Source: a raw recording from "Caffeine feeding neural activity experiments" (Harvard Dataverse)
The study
Five starved, tethered adult female Drosophila with GCaMP6f and tdTomato in all neurons were imaged in 4-min trials before, during and after drinking sucrose alone (one fly) or sucrose with low or high caffeine, to follow axon activity between brain and nerve cord. Trials of one fly are repeated measures.

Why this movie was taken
Unfed baseline of the sucrose-only control fly, starved 21-23 h, on an air-supported ball, starting 7 min before its feeding trial; no stimulus is listed. Top left: two-photon cross-section of the cervical connective, dorsal up (inferred), giant fibres at the dorsal midline; green GCaMP6f (calcium), magenta tdTomato (anatomy), not motion-corrected. Top right: GCaMP dF/F from a motion-corrected stack; black 0 or less, blue 40%, red 100%, orange 200%, yellow 300%, white 400% or more; F0 from this trial's dim frames; residual motion can mimic signal, mainly at edges. Bottom: synchronised side camera, head right, time-averaged, so steps are not resolved. 243 frames, 0.986 s each (16 scans averaged), 0-239.5 s; 0.48 µm/px across, about 0.5 vertically (inferred).

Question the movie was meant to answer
Before feeding, does calcium in the connective change over the trial, where and when, and how does this relate to the fly's visible behaviour?

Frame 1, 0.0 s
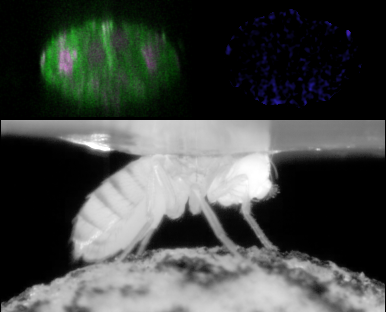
The cervical connective is the fly's neck cable. Descending axons carry commands from the brain to motor circuits in the nerve cord, and ascending axons return information about limb movement, posture and body state. This cross-section cuts both kinds together, so their signals cannot be separated by direction here. When axons fire, calcium enters and GCaMP6f brightens, while tdTomato, which does not sense calcium, marks the anatomy. The two large, round, GCaMP-poor profiles flanking the dorsal midline are probably the giant fibres, which in other work drive escape takeoff. A tdTomato-rich bundle lies on each side.

The trial probes what this traffic does in a starved fly before it drinks. Hunger can promote foraging, but whether this fly walks, and which axons follow, remains to be seen.

For now the fly is standing quietly: its legs are planted on the ball and look sharp even though the camera image is averaged over time. The connective is correspondingly near its low reference, with dF/F mostly at or just above zero. Faint patches are commoner ventrally, where they may be weak axon activity or noise over dim tissue; the small brighter spots at the lateral edges could be residual motion. Low dF/F means little calcium above this trial's dim frames, not silent axons.

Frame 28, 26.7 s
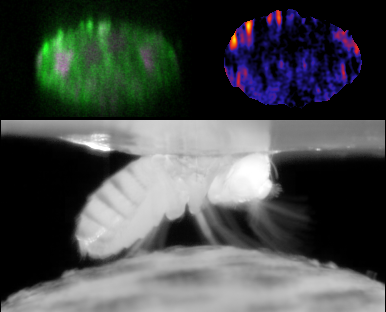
The fly has switched from standing to vigorous leg movement, most likely walking: its legs blur, with the forelegs sweeping ahead of the head, and the ball's texture smears as it turns. The switch came late, between about 22 and 27 s. Until then the legs stayed planted while the proboscis repeatedly protruded beneath the head, with only weak, diffuse changes in the connective. Proboscis motor neurons lie in the brain, so this movement need not send much traffic through the neck.

With leg movement, calcium rises sharply in separate bundles along the dorsal and lateral margins, strongest dorsolaterally on one side at roughly 200-300%, and more weakly elsewhere. These probably mix descending drive with ascending feedback from the legs. The connective also shifts and deforms, so some edge signal may be motion, but discrete GCaMP spots brighten without matching tdTomato gains, favouring real calcium entry. The giant-fibre region stays dark, consistent with locomotion rather than escape.

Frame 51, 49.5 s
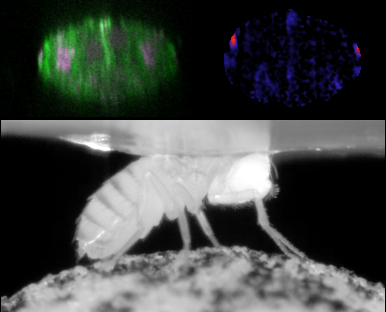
The fly alternates between leg-movement bouts and standing, and connective calcium follows. The ball stops by 28.7 s, but the forelegs keep sweeping in front of the head until about 30 s while the other legs stay planted. Dorsolateral bundles then hold about 170-300%, and by 29.7 s a paired ventromedial group reaches about 100%. By 31.7 s dF/F is near its reference. Lower foreleg sweeps at 32.7-33.6 s bring only about 50-85% in a few bundles, so how much the connective responds may depend on what the forelegs are doing. Between 38.6 and 41.6 s vigorous movement resumes, with all legs and the ball blurred, probably a faster walk.

This second bout recruits more axons: the dorsolateral bundles rise again, reaching 300-400%, and many ventrolateral and central bundles join at roughly 100-200% on both sides, with a dorsal midline streak near 100-140%. The return of the same dorsolateral bundles suggests a reproducible movement-linked population, though tissue motion also recurs with walking. The giant-fibre region stays mostly low.

The legs are planted by 47.5 s, and by 49.5 s most bundles are dim. Two dorsolateral edge spots remain near 100%, perhaps lingering calcium, posture-related firing or residual motion.

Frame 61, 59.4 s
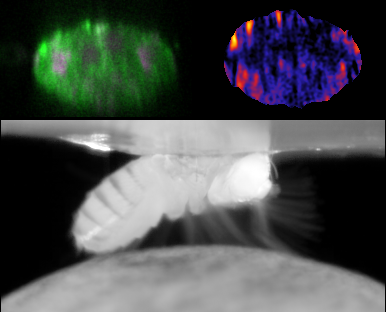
The fly stands for about 8 s, then bursts into a third bout of vigorous leg movement, and connective calcium again follows its behaviour. While the fly holds the same posture, the two dorsolateral spots at 49.5 s fade, weakening by 51.5 s and nearly gone by 52.5 s. A steady posture signal or fixed tissue displacement should have persisted, so this favours calcium being cleared after the bout or firing that wound down. Holding this stance therefore needs little axon activity above the reference.

Between 57.4 and 59.4 s the legs and ball blur, with the forelegs sweeping far ahead of the head, and dF/F rises almost together across the connective. The dorsolateral bundles on one side lead again at about 200-300%, with bilateral ventrolateral bundles near 100-200%. This resembles the second bout, supporting a recurring movement-linked population, probably descending drive plus leg feedback. The connective has shifted and its tdTomato has dimmed, so motion contributes, but the GCaMP-bright dorsolateral spot suggests real calcium entry. The giant-fibre region stays low.

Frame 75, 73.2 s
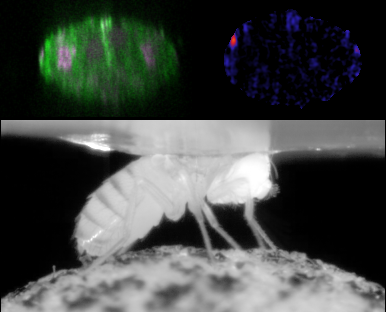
The third bout of leg movement runs on until at least 68.3 s and ends in two steps, which begins to separate the axon groups. Through the bout the forelegs keep sweeping ahead of the head, while the ball turns fast at some moments and little at others. Calcium stays high throughout, so it does not simply follow ball rotation, and by 68.3 s ventrolateral and central bundles reach roughly 100-200%.

By 71.3 s the middle and hind legs are planted on a still ball, but a foreleg still sweeps. Ventral calcium has mostly fallen, while one dorsolateral bundle stays near 300-400% and its opposite counterpart near 200%. The dorsolateral axons may therefore follow large foreleg movements, and the ventral ones whole-body stepping. Slower calcium clearance in strongly loaded axons, or a connective still displaced, could also explain the difference.

By 73.2 s all legs are planted and only one dorsolateral spot persists, at roughly 100-150%, much as after the second bout.

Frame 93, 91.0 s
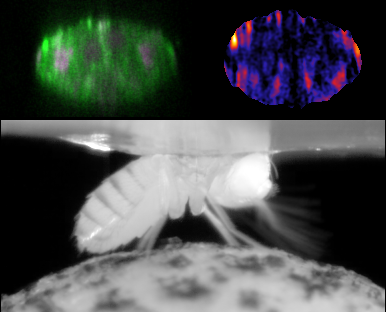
The fly makes several small movements that barely reach the connective here, then a whole-leg movement that fills it. The dorsolateral spot left from the third bout fades by 76.2 s. The proboscis protrudes at 75.2 s, and in that one sample a small dorsal bundle beside the midline reaches about 115%. It brightens as a discrete GCaMP spot while the tissue hardly moves, so real calcium entry is likely. At 79.2 s the forelegs sweep below head height over a still ball with the other legs planted, yet dF/F stays near reference both then and at 82.1 s. This weakens my suggestion that dorsolateral axons simply follow large foreleg movements. The proboscis then protrudes repeatedly from about 82 to 87 s with little connective calcium, so the dorsal spot does not accompany every extension. A small opposite-side edge spot lingers near 60-100% across these behaviours, so it may be residual motion or a small bundle unrelated to them.

Between 88.1 and 91.0 s a fourth bout begins: the middle and hind legs are repositioned, the ball has turned and the forelegs sweep. Dorsolateral bundles return at about 150-350%, with paired ventral bundles near 100%, while the giant-fibre region stays low. This recurring pattern probably reflects coordinated stepping or postural commands plus leg feedback.

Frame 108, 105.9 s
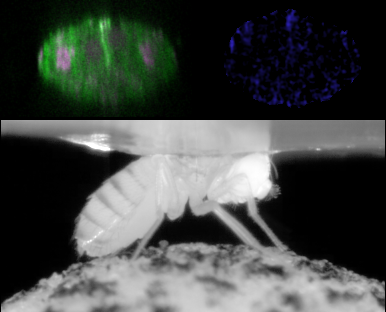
The fly alternates foreleg sweeping with whole-leg movement before coming to rest, and forelegs alone can accompany strong connective calcium. At 93.0 s the forelegs sweep high in front of the head while the other legs stay planted on a still ball. Dorsolateral bundles nevertheless hold about 250-370% and a paired ventromedial group near 100%, as ventrolateral bundles fade. By 96.0 s the sweeps are lower and only one dorsolateral spot remains. The height or aim of the sweep may therefore matter more than which legs move. The ventromedial pair also stood out during the high sweeps at 29.7 s, but not during the lower ones at 79.2 s. In other flies, paired ventral descending axons, one pair lateral and one medial, are active during head grooming, whereas walking axons are mostly dorsal [PMC9605690]. These high sweeps may thus be head grooming or reaching toward the head, though contact with the head is not resolved, and calcium carried over from repositioning or tissue displacement could contribute.

At 99.0-100.9 s all legs and the ball blur, probably walking, and the broad bilateral pattern returns. By 102.9 s the ball is still and the forelegs sweep high again; over the next second ventrolateral calcium falls more than the ventromedial pair. By 105.9 s all legs are planted and nearly everything is at reference, so any lingering calcium cleared within about 3 s.

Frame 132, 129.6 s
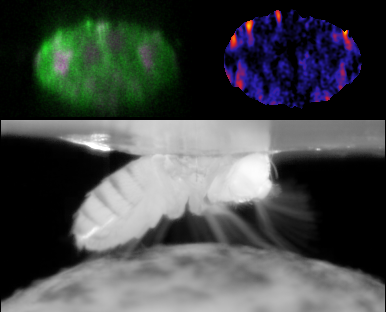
The fly makes its longest rest since first moving, then starts a new bout of vigorous leg movement, and connective calcium again separates the two states. From 105.9 to 128.7 s it stands on a still ball and dF/F stays near reference. The rest is not wholly motionless: the middle legs shift slightly between about 113.8 and 118.8 s, a foreleg sweeps faintly at 118.8 s, and from 116.8 s the proboscis repeatedly protrudes beneath the head. These bring only faint spots of about 40-50% at the lateral edges. Quiet stance, slight postural adjustment and proboscis extension therefore need little detectable calcium in these axons above this trial's dim frames.

Between 128.7 and 129.6 s all legs and the ball blur, probably walking, with the forelegs sweeping ahead of the head. Dorsolateral bundles rise to about 200% on both sides, joined by a dorsal spot beside the midline and lateral to ventrolateral bundles near 100%, while central axons change little. The dorsal spot brightens in GCaMP without a matching tdTomato gain, favouring calcium entry, although the connective has shifted and blurred. The fast return after long quiet suggests movement-locked descending drive and leg feedback, not a slow drift in excitability. The giant-fibre region stays low.

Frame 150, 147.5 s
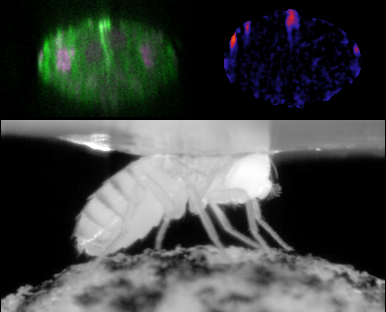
The fly moves its legs in bursts until about 145.5 s, then stands by 147.5 s, and its connective activity follows the bursts. At 132.6 s dorsolateral bundles reach about 300-400% and ventral bundles on both sides 100-200%. At 137.6 s the legs are briefly planted on a nearly still ball and ventral calcium falls to about 50-70%. It is still low at 138.6 s, when the legs and ball blur again, and regains about 100% a second later. Another short pause at 140.5 s takes most ventral bundles to near reference while one dorsolateral bundle holds about 250%. Ventral traffic therefore tracks these pauses closely and can lag a restart by about a second, whereas dorsolateral calcium falls only part of the way. Growing drive and feedback, or calcium accumulating, could explain the lag.

A dorsal midline bundle, distinct from the off-midline spot at 129.6 s, stays near reference early in this bout, brightens from 142.5 s, and is still near 100% when the legs are planted at 147.5 s, as most other axons fall. Its GCaMP brightens between the giant fibres without a matching tdTomato gain, favouring calcium entry. It was also bright during the second and third bouts, so it probably belongs to some kinds of movement and outlasts them. A signal of stopping remains possible. The giant fibres stay dark.

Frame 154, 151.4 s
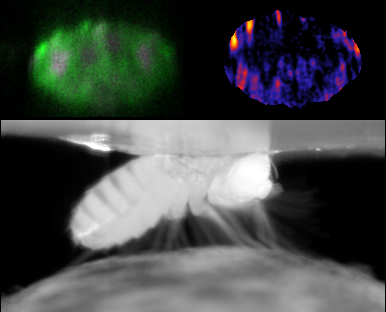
The fly pauses for only a few seconds before a new bout of vigorous leg movement, and its connective empties and refills with calcium accordingly. The midline bundle fades from about 100-150% to near reference by 149.4 s while the legs stay planted. A sustained posture signal is therefore unlikely, and slow calcium clearance or a brief stopping-related signal fits better. Its streak remains visible in raw GCaMP, so much of that brightness is resting signal. The proboscis protrudes at about 148.5 s without recruiting the connective.

By 150.4 s the forelegs sweep and the ball turns, but only dorsolateral bundles on one side clearly rise, to about 100-150%. A second later, as all legs blur, they reach 200-300%, joined by opposite dorsolateral and paired ventrolateral bundles. This staggered build-up may reflect growing descending drive and leg feedback, or GCaMP6f accumulation; one-second averaging cannot show which comes first. The connective has shifted, so edge values are uncertain. The giant-fibre region stays low.

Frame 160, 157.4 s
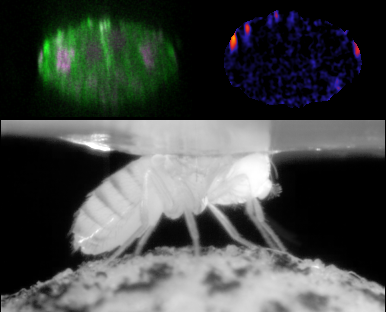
The fly breaks this bout into bursts, and two axon groups follow it differently. All legs and the ball blur until 152.4 s; by 153.4 s the ball is nearly still while a foreleg keeps sweeping, and ventral calcium falls from about 100-125% to about 50% by 154.4 s. When the fly moves its legs and turns the ball again at 155.4 s, ventrolateral bundles on both sides return to about 120-130%, then fade within a second as mainly the forelegs sweep.

The dorsolateral bundles instead stay at about 200-375% on the stronger side throughout, and about 100-200% remains at 157.4 s, when the legs are planted apart from slight foreleg blur. This revives the idea that ventrolateral traffic accompanies whole-leg movement and dorsolateral traffic also accompanies foreleg sweeps, although the quiet sweeps at 79.2 s and the late ventral return after the pause at 137.6 s show that neither link is immediate or fixed. Slow clearance or edge displacement could prolong the dorsolateral signal. The giant-fibre region stays low.

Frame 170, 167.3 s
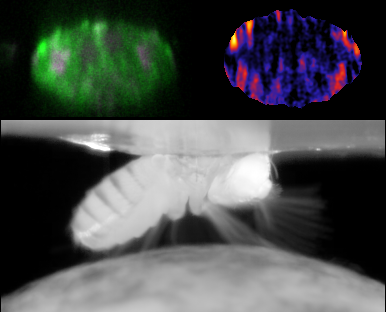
The fly settles and then launches another vigorous bout, so connective calcium drains and refills. The middle and hind legs stay planted from 157.4 to 162.3 s, but the forelegs do not stop at once. At 158.3 s a wide foreleg sweep coincides with a rise in one dorsolateral bundle from about 115 to 250%, while its stronger neighbour keeps fading from 190 to 140%. As the sweeps become lower and smaller after 159.3 s, both decline to near reference by 162.3 s. One dorsolateral bundle thus seems to respond to the forelegs, while the other winds down or clears more slowly. The neighbour's five-second fade is longer than the roughly 1 s decay expected of such calcium signals [PMC10076225], favouring continued firing. A small tissue shift at 159.3 s does not outlast the fade.

By 164.3 s all legs and the ball blur, probably fast walking, but only dorsolateral bundles and a dorsal spot beside the midline clearly rise, to about 100-150%. Paired ventrolateral bundles exceed 100% by 165.3 s, and one dorsolateral bundle reaches about 300% by 167.3 s, when small central patches join. This repeats the earlier staggered build-up, consistent with growing descending drive and leg feedback, or calcium accumulating during sustained firing. Tissue shift makes edge values uncertain; the giant-fibre region stays low.

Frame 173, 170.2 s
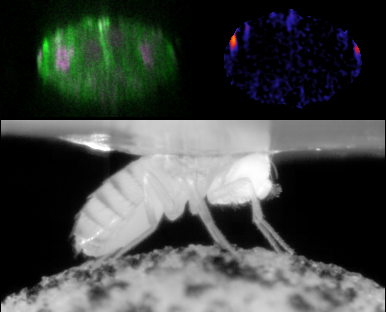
The fly stops within about a second, and its axon groups quieten at different rates. At 168.2 s the legs and ball still blur, though leg outlines are emerging, and calcium remains widespread. By 169.2 s the legs are planted on a still ball, with only faint foreleg blur. Ventrolateral bundles have dropped from about 100-150% to mostly below 50%, and they reach reference by 170.2 s.

The dorsolateral bundles remain near 300% at 169.2 s, then fall to about 200% on one side and 100% on the other. The connective hardly moves during that last step, so changing displacement is unlikely to explain the fall. The strongest bundle also loses a smaller fraction than the ventral axons, so its higher starting level alone may not explain its persistence; firing that winds down later or slower calcium clearance could.

The off-midline dorsal spot fades by 170.2 s, while the midline bundle rises only faintly, weakening the idea that it signals every stop. The giant-fibre region stays low.

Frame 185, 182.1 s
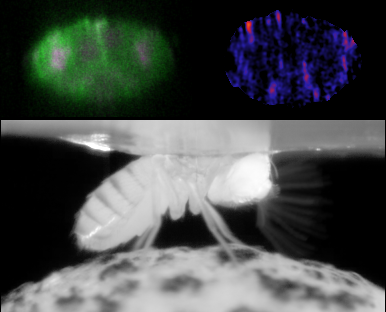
The fly makes a brief whole-leg burst, stands, then shifts into wide foreleg sweeping, and its connective responds unevenly. At 172.2 s all legs and the ball blur as dorsolateral bundles reach about 200%, with weaker ventral calcium. By 174.2 s the ball is still and only the forelegs clearly sweep, yet the dorsolateral signal persists at about 170%. Its main bundles fall to near reference by 176.2 s, despite one foreleg still sweeping low. This drop within 2 s suggests that the slower fade after 157.4 s reflected continued firing more than slow calcium clearance.

At 178.1 s the fly stands with most axons at reference, but one dorsolateral edge spot grows to about 150-200%. Raw GCaMP also shows it, so it may be a small active bundle, although edge motion remains possible.

At 180.1 s high, wide sweeps bring mainly dorsolateral spots. By 182.1 s the middle legs have shifted, the sweeps continue at head height, and ventral patches of about 70-100% appear, with the paired ventromedial group standing out over the ventrolateral bundles as it did during the high sweeps at 93.0 s. This fits a link between that pair and foreleg movements aimed near the head. The connective has shifted and blurred, so the patches are uncertain. The giant-fibre region stays low.

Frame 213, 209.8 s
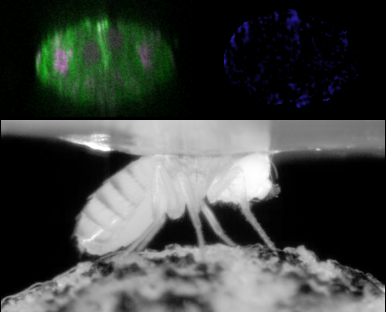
The fly nearly settles, then makes another vigorous bout and stops, and its connective again empties and refills. At 187.0 and 191.0 s one foreleg sweeps low over a still ball, and at 192.0 s the proboscis protrudes, yet dF/F stays near reference apart from a small dorsolateral edge spot. The ventral patches at 182.1 s vanish while the middle and hind legs keep nearly the same stance, so they did not reflect holding that posture.

From 195.0 to 206.8 s the legs and ball blur, probably walking, except for a pause near 197.9-198.9 s. Dorsolateral bundles reach about 200-400%, always strongest on the same side. In the pause only the forelegs clearly sweep, at head height at first, while the other legs are planted on a still ball; a paired ventromedial group and the ventrolateral bundles are still near 120% at 197.9 s, then decline. Ventrolateral activity is about 1.3-1.8 times stronger on the favoured dorsolateral side at 196.0-202.9 s but about equal on both sides at 203.9-205.9 s. This evening-out may reflect changing turning commands or leg feedback, though tissue shift could contribute and turning is unresolved here.

The dorsal midline bundle joins from about 202.9 s, near 100%, and leaves only a faint trace when the fly stands at 209.8 s. Its rise during movement argues against a purely stop-related signal. The giant-fibre region stays low.

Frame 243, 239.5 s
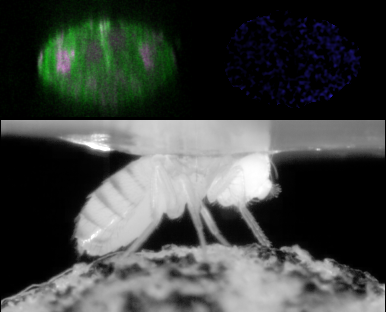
The fly ends the trial in its longest leg rest, extending its proboscis again and again, and the connective carries little calcium above its reference. Its legs shift slightly by 214.8 s, then stay planted on a still ball to 239.5 s. From about 211 to 237 s the proboscis reaches down beneath the head roughly every 2-3 s, at least 11 times, without touching food. This extension rhythm runs mainly through motor neurons whose dendrites lie in the brain [PMC7316511], which fits the quiet neck. Some ascending axons do count successive extensions in other flies [PMC10076225], but no comparable build-up is detectable here; a few thin axons could be missed.

Dorsolateral and ventral traces are gone by 214.8 s, while the faint dorsal midline trace, below about 40%, has nearly vanished by 224.7 s. Those axons may clear calcium slowly or keep firing weakly after movement. The fine scattered speckle at 219.7 and 239.5 s forms no bundles, so it is probably noise.

Before feeding, then, connective calcium rises in repeated, movement-linked episodes, led dorsolaterally and joined variably by ventral bundles. Resting GCaMP relative to tdTomato stays within a few per cent across rests, so there is no upward drift. The activity probably reflects motor commands and leg feedback, which this cross-section cannot separate. The giant-fibre region shows no clear activation.

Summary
The cervical connective carries commands down from the brain and information about limb movement and posture back up. GCaMP6f reports calcium entering these axons as they fire. This starved fly stood until about 25 s, extending its proboscis repeatedly, with dF/F near reference. It then alternated rests with vigorous leg movement, probably walking, beginning near 25, 39, 58, 89, 97, 129, 150 and 164 s, with later bursts near 172 s and from 195 to 207 s. Short pauses broke up several bouts (137.6, 140.5, 153.4, 197.9 s).

In most bouts, dorsolateral bundles rose first or most strongly, often to 200-400%, and ventrolateral bundles joined variably at about 100-200%. Build-up was sometimes staggered over one to three seconds (150-151, 164-167 s). When legs were planted, ventral calcium usually fell first and dorsolateral calcium cleared over the next few seconds. Small postural shifts and most proboscis extensions recruited little. From about 210 to 239.5 s the fly kept its legs at rest but extended its proboscis at least 11 times, and the connective stayed near reference. The giant-fibre region showed no clear activation.

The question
Largely answered for this one trial. Connective calcium changes repeatedly before feeding and tracks leg movement: averaged over the whole section, dF/F has a median near 4% in quiet stance, 15% when only the forelegs sweep, and 31% when the legs and ball move. It is led dorsolaterally. Resting GCaMP relative to tdTomato stays within a few per cent, so there is no upward drift. The match is imperfect: foreleg sweeps occurred with a quiet connective (79.2 s) and an active one (93.0 s), and some bundles stayed bright after the legs were planted (73.2, 147.5 s).

The movie cannot separate commands from feedback, resolve steps or show which comes first. Tissue shifts during bouts make edge values uncertain. It is one trial of one fly, so it provides a baseline and says nothing about sucrose or caffeine.

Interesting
Dorsolateral axons outlast ventral ones as movement stops. Over eight stops or marked slowdowns, one second later the ventrolateral bundles on one side kept about a third of their signal and the strongest dorsolateral bundle about two thirds. It may carry a lingering motor state, respond to remaining foreleg movement (one neighbour rebounded with a sweep at 158.3 s), or clear calcium more slowly. I am confident of the lag, but not its cause. Imaging descending and ascending axons separately, with motion-corrected GCaMP/tdTomato ratios and leg tracking, would test this.

A dorsal midline bundle reaches about 100% or more in some bouts (41-46, 70, 143-147, 203-205 s) but stays weak in others (129-137, 151-159, 164-168, 195-200 s), and it often outlasts movement. It may mark particular actions rather than stopping itself. Calcium entry is likely, because tdTomato does not brighten to match; the meaning is a guess. Aligning many bouts to high-speed video, then silencing identified midline axons, could test it.

Foreleg sweeps differ. High sweeps in front of the head with the other legs planted come with a paired ventromedial bundle that stands out over the ventrolateral ones (29.7, 93.0, 103.9, 182.1 s); lower sweeps mostly do not (32.7, 79.2, 158.3 s). In other flies a paired medial-ventral set of descending axons is active during head grooming [PMC9605690], so these may be grooming movements. Confidence is moderate for the pattern and low for the identity, because contact with the head is not resolved and calcium may carry over. Joint tracking at high frame rate while imaging labelled grooming axons could settle it.

